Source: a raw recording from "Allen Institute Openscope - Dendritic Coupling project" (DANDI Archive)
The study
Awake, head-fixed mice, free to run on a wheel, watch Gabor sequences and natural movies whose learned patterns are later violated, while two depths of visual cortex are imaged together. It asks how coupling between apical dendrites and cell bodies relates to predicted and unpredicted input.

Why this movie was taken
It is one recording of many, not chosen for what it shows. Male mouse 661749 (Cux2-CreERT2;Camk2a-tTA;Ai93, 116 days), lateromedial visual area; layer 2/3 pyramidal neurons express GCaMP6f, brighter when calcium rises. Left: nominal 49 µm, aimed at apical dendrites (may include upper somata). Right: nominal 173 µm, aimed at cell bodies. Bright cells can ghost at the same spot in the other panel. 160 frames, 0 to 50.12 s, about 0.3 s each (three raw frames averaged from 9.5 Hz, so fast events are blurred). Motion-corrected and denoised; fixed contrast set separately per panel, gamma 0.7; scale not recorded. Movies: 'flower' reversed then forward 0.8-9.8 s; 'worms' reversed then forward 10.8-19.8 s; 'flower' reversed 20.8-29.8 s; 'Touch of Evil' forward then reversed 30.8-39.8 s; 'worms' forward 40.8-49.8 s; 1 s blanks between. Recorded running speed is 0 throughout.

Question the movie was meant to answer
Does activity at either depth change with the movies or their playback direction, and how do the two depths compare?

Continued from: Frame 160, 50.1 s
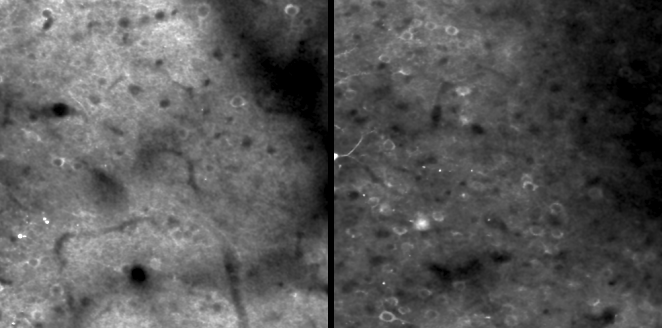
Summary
Layer 2/3 pyramidal neurons receive much of their feedforward input near the soma and much long-range feedback on apical tufts. Their spikes raise somatic calcium, which GCaMP6f reports. Here sparse single-cell firing rode on small neuropil swings, a few percent of the signal, that were shared by both depths; neuropil rose near 1.6, 6.6-7.3, 14-15, 36.9-37.2 and 44.1 s and was lowest near 17 s. Deep somata fired in turn during 'flower' (1.6, 5.0-7.3, 8.2 and 9.1-9.8 s), and several of the same cells fired again in the second 'flower' block (26.2-29.6 s). The lower cell of a touching pair burst at 10.1, 19.5 and 41.9 s. A shallow dendrite and finer branches brightened at 14.5-15.8 s. One upper layer 2 neuron saturated at 16.7 s and again from 43.8 to 45.1 s. Most transients faded within one or two seconds, as expected when spiking stops and calcium is cleared.

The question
The movie answers only partly. The best sign of stimulus drive is that the two 'flower' blocks resemble each other at the same delay after onset: activity patterns across active sites correlated at 0.27 in the deep plane and 0.31 in the shallow plane, above every time-shifted comparison (at most about 0.2). Other movie pairs gave 0.07 or less, including the two 'worms' blocks. Movie onsets and ends gave no consistent response: neuropil rose after the first onset but not after each later one. Direction cannot be judged, because the switch time is not recorded and each condition was shown once. The depths compare as similar slow neuropil swings with different local events: mainly somata in the deep plane, mainly short processes, one extended dendritic event and a few upper somata in the shallow plane. Light shared between planes may inflate the match. Similar swings occurred in the same mouse's Gabor session, so they are not specific to movies. No dendrite can be traced to a deep soma, so coupling remains unanswered.

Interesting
First, four deep neurons active together at 6.0-7.3 s fired again at 26.2-27.1 s, each time about 5-6.5 s after 'flower' began. They may answer one scene, and the first clip may still have been playing in reverse. I am confident of the recurrence, unsure of its cause; the recorded switch time and many repeats would test it.

Second, the shallow stretch and cluster that lit at 14.5-15.8 s were also lit together at 0.0 s, which supports one tuft. A dendritic spike or back-propagation from an unseen soma could do this. Confidence in one tuft is moderate; volumetric imaging of sparsely labelled cells, or somatic patch recording, would test it.

Third, a shallow process and a distant deep soma peaked in the same frames at 9.8 and 37.2 s. They could be a dendrite and its soma, or two cells sharing drive, since neuropil rose both times. Confidence is low; tracing the process between planes, or correlating the pair over the full session, would test it.

